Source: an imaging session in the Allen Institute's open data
# Fast gratings quiet most inhibitory neurons in the upper visual cortex

Inhibition in the cortex is often pictured as a brake that is pressed harder as the input grows. The inhibitory neurons in this patch of mouse primary visual cortex mostly did the opposite. They were busy in front of a blank grey screen and at least as busy during faint stripes. When the stripes became bold and fast, four in five of them turned their activity down. A small, mostly deep group, about one cell in seventeen, clearly turned it up.

Strong vision therefore changed which cells were active in the inhibitory network, while lowering the average. The network had two other surprises. Nearly three quarters of its cells shared the same least effective orientation. And when a bold, slow grating vanished in front of the still mouse, the network often rang briefly at about four cycles per second.

## The circuit and the experiment

The upper cortex holds several families of inhibitory neuron, known from other work. Parvalbumin (PV) cells inhibit the cell bodies of excitatory neurons and tend to follow local excitation. Somatostatin (SST) cells inhibit dendrites and most other inhibitory types. VIP cells inhibit SST cells and become active during running. Neurogliaform cells, common in layer 1, spread slow inhibition near the surface. These families inhibit one another, so a stimulus that recruits one can silence another.

Here all the families carried the same calcium indicator, jGCaMP8s, in one male mouse about 20 weeks old. They were watched together but could not be told apart, so every cell-type name given to a recorded cell below is a guess. Two-photon imaging followed 574 cell bodies in a column 400 µm wide, at eight depths from 48 to 310 µm. That spans layer 1 to about the bottom of layer 2/3. Activity is given as ΔF/F, the percentage by which a cell's fluorescence exceeds its own baseline. Differences in it are given in points, and zero need not mean silence.

The session belongs to a project on learning, but it involved no task. For about an hour the mouse watched 1,094 drifting gratings, each lasting two seconds, with a second of grey between them. The stripes were broad, repeating every 25 degrees. Two blocks varied contrast from 5% to 80% at a drift rate of one cycle per second (1 Hz). Two others held contrast at 80% and varied the rate from 1 to 15 Hz, or 25 to 375 degrees per second. Each used eight directions. There were 26 blank trials, and six minutes of grey in mid-session. The mouse ran 38% of the time.

The logged stimulus times were 20 seconds early and were realigned to the neural responses. The identity of each grating was recovered from the order of the stimulus codes. The responses support that order, but the absolute angles are assumed.

## Bold, fast gratings push the network below its resting level

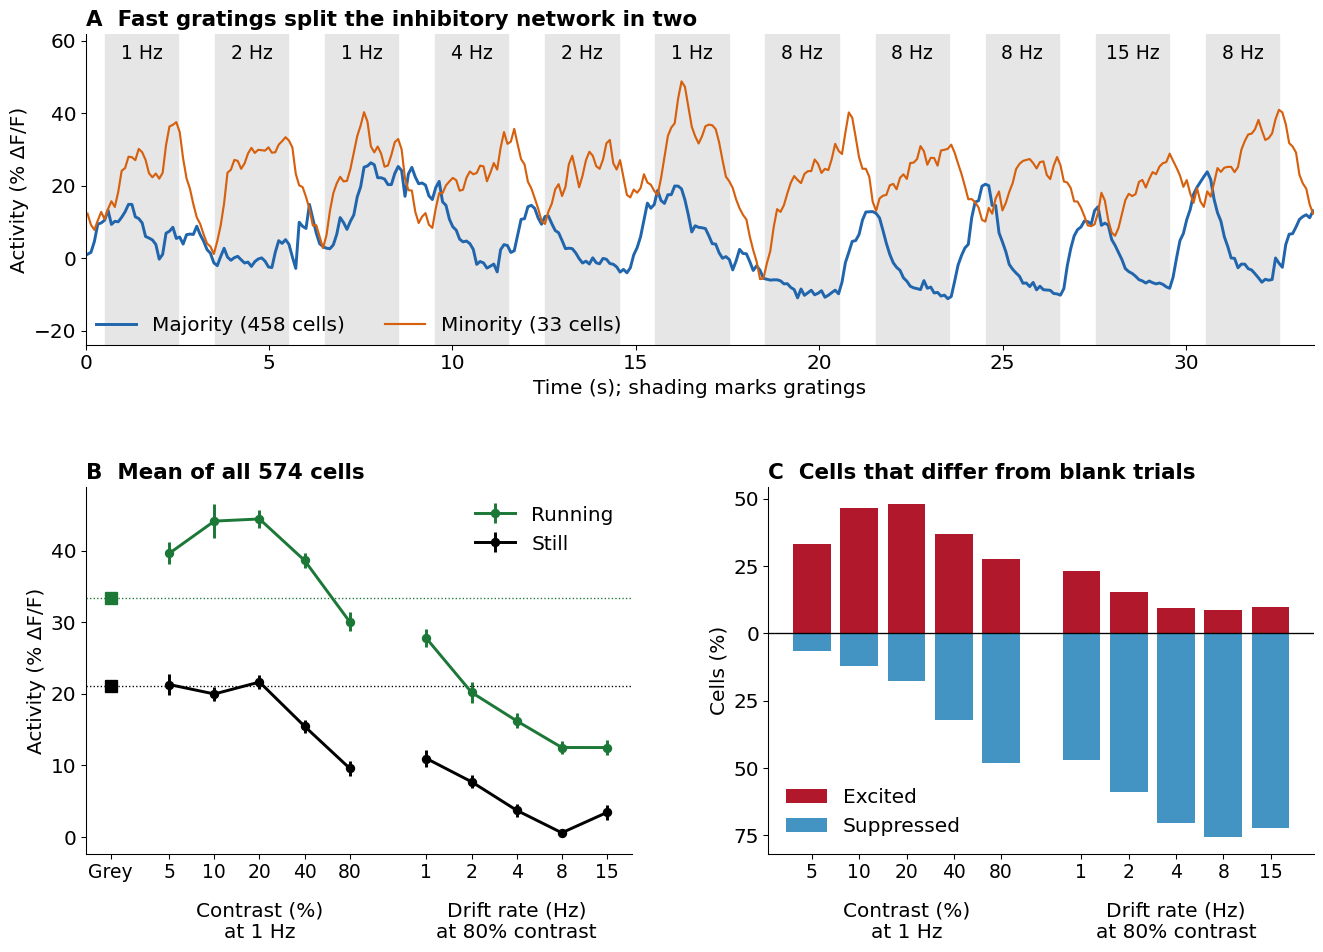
With the mouse still, the average cell sat at 21% ΔF/F on the grey screen. Gratings of 5% to 20% contrast left that average almost unchanged. A grating of 80% contrast at 1 Hz halved it, to 10%, and speeding the grating to 8 Hz brought it to 1% (panel B). Running lifted the whole curve and gave faint gratings an advantage over grey. The running network went from 33% on grey to 44% at moderate contrast, then down to 13% at 8 Hz. Firing estimated from the calcium signals fell at 8 Hz to about a third of its grey-screen level.

Single cells changed sides along the way (panel C). Compared with blank trials, and allowing for running, a 20% grating excited 48% of cells and suppressed 18%. An 8 Hz grating excited 9% and suppressed 76%. Measured against the moment before each grating, 458 cells fell significantly at 8 Hz. These are called the majority below. They lost half their activity in about half a second, and regained it within a second of the grating's end. During a run of fast gratings, their peaks fell in the grey gaps (panel A).

The effect was very dependable. Of 422 cells suppressed in the first drift-rate block, 420 fell again in the second, about half an hour later. It did not come from the glow of surrounding fibres, since 516 cells fell with none of that glow removed and 424 with all of it removed. Nor did it depend much on the block. The one stimulus common to both kinds of block gave almost the same activity in each, 10% and 11% in the still mouse.

Part of this is expected. Millman and colleagues (2020, eLife) found that VIP cells favour low contrast and are suppressed by high contrast. They also found that layer 2/3 excitatory cells, as a population, respond more to faint gratings than to bold ones. The breadth of the suppression is the surprise, because it takes in too many cells to be VIP cells alone. With smaller, finer, briefer gratings at 2 Hz, Bugeon and colleagues (2022, Nature) found most inhibitory families mainly excited. A likely explanation is that broad, fast gratings reduce the local excitation on which most inhibitory cells depend. Excitatory cells were not recorded, so this remains an inference.

## A deep minority moves the other way

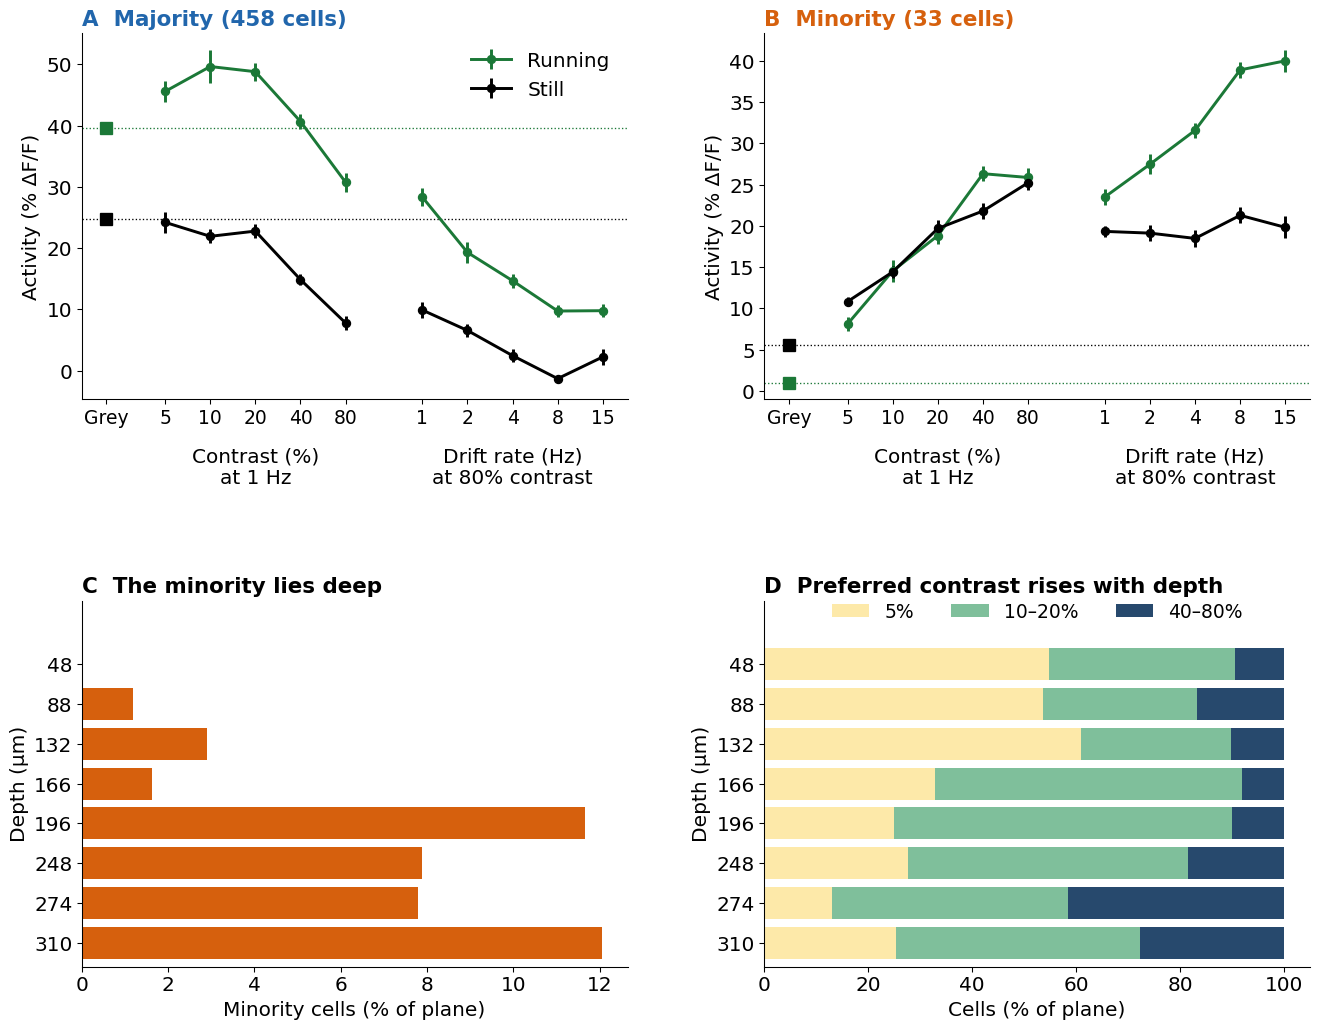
At the far end of a continuous spread of responses, 33 cells rose during 8 Hz gratings whether or not the surrounding glow was removed. Another 21 rose only after its removal and are left out as uncertain. Of the 33, 29 lay at 196 µm or deeper, where they made up a tenth of the cells. The shallowest plane held none (panel C). The four deeper planes were imaged with a separate beam, which may sharpen this and other differences with depth.

These cells were nearly a mirror image of the majority (panels A and B). They were quiet on grey, at about 6% ΔF/F in the still mouse, and climbed steadily with contrast to 25%. Twenty-four of them preferred one of the two highest contrasts, compared with only 39 of the 458 majority cells.

Running also treated the two groups differently. It raised the majority under every condition, by 15 points even on grey. It did not raise the minority on grey, and did little for them during slow gratings. But during gratings at 8 and 15 Hz it added about 15 points, and 30 of the 33 cells gained. That extra boost for fast gratings was weaker, though still present, with the surrounding glow left in. These cells thus appear most active when the animal is moving and the scene is moving fast.

A subset of SST cells is the natural candidate. SST cells, imaged in layer 4, prefer high contrast in Millman's study, and running strengthens their responses to large stimuli (Dipoppa and colleagues, 2018, Neuron). The match is imperfect, because Dipoppa also found that running raises most SST cells on a grey screen. Nor did a liking for high contrast usually protect a cell from speed. The 109 cells that preferred 40% or 80% contrast, taken together, fell from 20% ΔF/F at 1 Hz to 4% at 8 Hz in the still mouse.

It is tempting to conclude that the minority silences the majority. Their opposite contrast curves fit that idea, but it cannot easily be the whole story. In the still mouse, going from 1 to 8 Hz barely changed the minority, from 19% to 21%, while the majority dropped from 10% to −1%. Repeats of the same fast grating gave no clear evidence either way, since the correlation between the groups changed sign with how baseline and glow were treated. Direct inhibition may contribute to the effect of contrast. The effect of speed probably also needs a loss of excitation, or inhibition from cells below the imaged depths.

## Cells near the surface are busiest when there is little to see

Preferred contrast rose with depth (panel D above). Among 217 cells at 48 to 132 µm, 56% were most active at the lowest contrast, and 12% at 40% or 80% contrast. Among 236 cells at 248 to 310 µm, the shares were 22% and 29%. Individual cells largely kept their preferences between the two contrast blocks, with a rank correlation of 0.78.

Preferring the faintest grating often just meant being least suppressed by it. Only about one in eight of the shallow cells with that preference rose significantly above blank trials. As a group they exceeded their grey-screen level only while the mouse ran.

The shallow cells were also more tied to behaviour and more often suppressed. Running on grey raised them by 16 points, against 9 points for the deep cells. Fast gratings suppressed 89% of them, against 69%. The top of the column was thus most active when the animal ran and there was little to see.

This gradient probably reflects a changing mix of families, with VIP and layer 1 cells above and more PV and SST cells below. It may also reflect their input, since excitatory cells below layer 2/3 prefer higher contrasts too (Millman and colleagues). The gradient is a tendency only, as every plane held cells of each preference.

## Most cells share a worst orientation

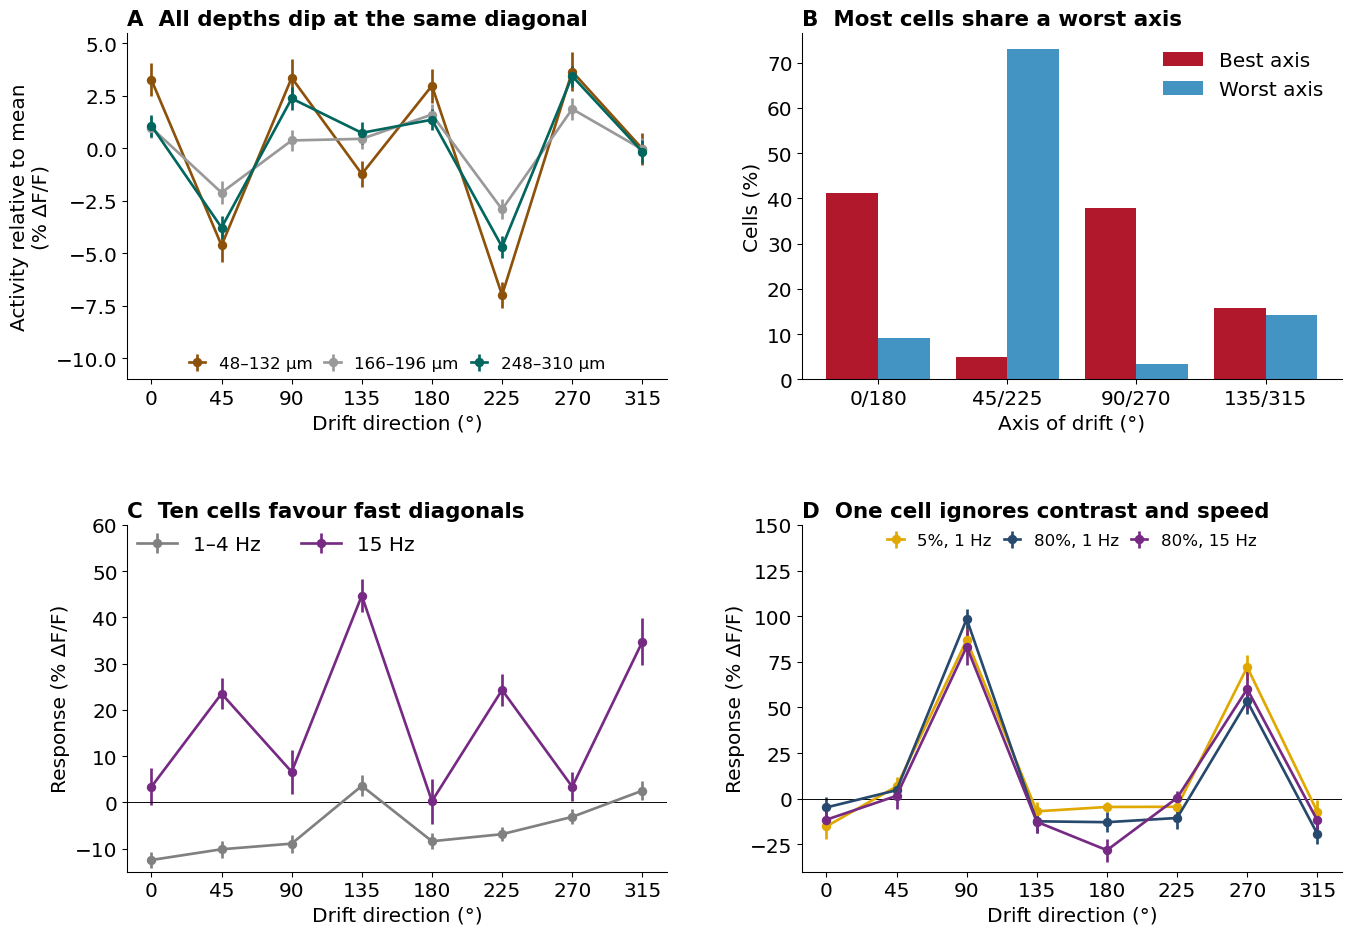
Mouse visual cortex lacks the orderly orientation columns of cats and monkeys, so the preferences of hundreds of neighbours might be expected to cancel. Here they added up. For 419 of the 574 cells (73%), the least effective gratings drifted along one diagonal, the 45°/225° axis. Only 29 cells liked that axis best, while 79% preferred horizontal or vertical drift (panels A and B). These figures pool contrasts from 10% upward and rates up to 4 Hz.

In the population average, the gap between the best and worst axes was 7 points. That is more than half the effect of running on grey, and three times the largest gap in 2,000 shuffles of the trials. The dip appeared at all eight depths, in all four quarters of the field and in all four blocks. It was present whether the mouse ran or sat. The surrounding fibres showed it too, but 62% of cells kept the same worst axis with all their glow removed. The deep minority was not especially active on that diagonal, so it is unlikely to have carved the dip.

Orientation mattered much more than direction. VIP cells are reported to favour faint front-to-back motion strongly. In this mixed population, faint gratings in the presumed front-to-back direction gave 31% ΔF/F, and the reverse direction gave 29%.

Many inhibitory cells are thought to pool input from nearby excitatory cells of all preferences. If so, any imbalance in that pool would be copied into nearly all of them, and the shared dip would reveal a local shortage of drive for one diagonal. The imbalance could belong to this part of the visual map or to this animal. It could also arise from the way the screen met the eye.

## A few cells break the pattern

One cell at 310 µm signalled orientation and almost nothing else (panel D above). It responded to drift along the 90°/270° axis and stayed near baseline for the others. Its response on that axis was 80 points at 5% contrast and 72 points at 80% contrast. Across a sixteenfold range of contrast and a fifteenfold range of speed, it stayed between 70 and 102 points, and it kept its tuning in all four blocks. Such a cell may be driven by a small set of similarly tuned, very sensitive inputs. A stray labelled excitatory cell cannot be excluded.

Ten cells at 132 to 310 µm, the clearest of about twenty, favoured fast diagonals (panel C above). At 15 Hz, diagonal gratings raised them by 32 points on average, while horizontal and vertical drift raised them by 3. The same diagonals at 1 to 4 Hz lowered them by 3 points, though the cells already leaned toward one diagonal, and at 8 Hz raised them by about 17. All ten showed the preference in both drift-rate blocks, and only three belonged to the minority described above. They may receive input tuned to fast, oblique motion. However, a 15 Hz grating jumps a quarter of a cycle on each screen refresh, so a quirk of the display could contribute.

## The network rings when a bold, slow grating ends

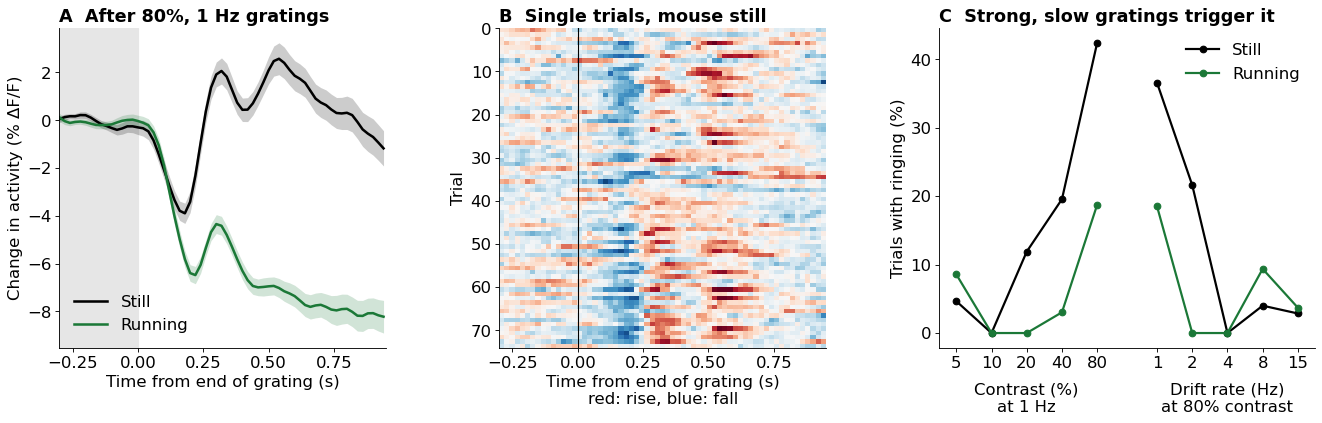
When an 80% contrast, 1 Hz grating disappeared in front of the still mouse, the cells dipped together about 0.2 seconds later. They rebounded at about 0.3 seconds and peaked again at about 0.55 seconds (panel A). The rhythm, roughly 4 Hz, lasted only two or three cycles. It was visible on single trials (panel B), and the surrounding inhibitory fibres showed it at all eight depths.

A trial counted as ringing if its power near that frequency exceeded 99% of still periods on the grey screen. By that measure, 29 of 74 still trials rang (39%), compared with 11 of 59 running trials (19%). In the running mouse, the average kept a small first rebound and lost the second. Ringing after a grating grew more common with contrast and less common with speed (panel C). It followed only 2 of 95 faint gratings and 3 of 85 fast gratings in the still mouse.

That last result is informative. Fast gratings suppressed the cells most deeply, yet the cells recovered from them smoothly. The ringing is therefore unlikely to be a simple rebound of inhibitory cells from their own suppression. The fastest gratings instead set it off as they began, on about a third of still trials at 15 Hz. Brain movement is a poor explanation, because the rhythm was strongest when the mouse was still and depended on what it had just seen.

Bouts of activity near 5 Hz are known in mouse visual cortex, both spontaneous and visually evoked (White and colleagues, 2026, Communications Biology). Familiar stimuli promote them (Gao and colleagues, 2021, Journal of Neuroscience). The loop between thalamus and cortex is one proposed source. A plausible guess is that both triggers abruptly cut the drive to that loop, which then fires in bursts and carries the inhibitory cells with it. This session cannot say whether familiarity contributed.

## Shared fluctuations persist on the grey screen

During six minutes without gratings, the majority stayed active and the minority stayed low. The largest shared fluctuation accounted for 23% of the cells' variance and followed running closely, with a correlation of 0.88. Cells that followed running more closely tended to be the ones that fast gratings suppressed more, though the link was modest (rank correlation 0.29).

Structure remained once running was allowed for. Pairs of cells that fluctuated together on grey also did so across repeats of a grating, and the two patterns of coupling correlated at 0.59. These pairs were more than 40 µm apart sideways, so overlapping light is an unlikely cause. Coupled pairs also tended to share direction tuning (0.26) and tuning for contrast and speed (0.28).

Much of that link to tuning came from one remaining network-wide fluctuation, perhaps arousal, which was not measured. Without it, the two tuning correlations fell to 0.07 and 0.14, while the match between grey and gratings stayed above 0.4. The cells thus kept stable partners, possibly members of the same family, but those partners were only weakly alike in their visual preferences.

The first gratings after a stretch of grey drew unusually large responses. The first of the session raised cells in the top two planes by 55 points, and the first after the mid-session pause raised them by 42. These were their largest and third-largest responses in 1,094 trials, although the same 20% contrast usually added only 7 points. Deep cells also rose, by 33 and 26 points against a usual 11. The mouse started running at the first event, and a running start on an ordinary trial once gave 43 points near the surface. It was already running before the second. Two events prove little, but they hint at surprise, or at input that has recovered from adaptation.

## What the session suggests

In this one column of one mouse, most inhibitory cells were sustained by running and by weak or absent visual patterns. Bold, fast motion quieted them and left a few, mostly deep, cells active. Calcium in cell bodies does not measure the inhibition that excitatory neurons receive, and a few strongly connected cells could outweigh many quiet ones. If the minority are SST cells, fast motion during running would concentrate inhibition on dendrites while relaxing most of its other sources. Identifying those 33 cells by their genes, and recording their excitatory neighbours, would test that guess.

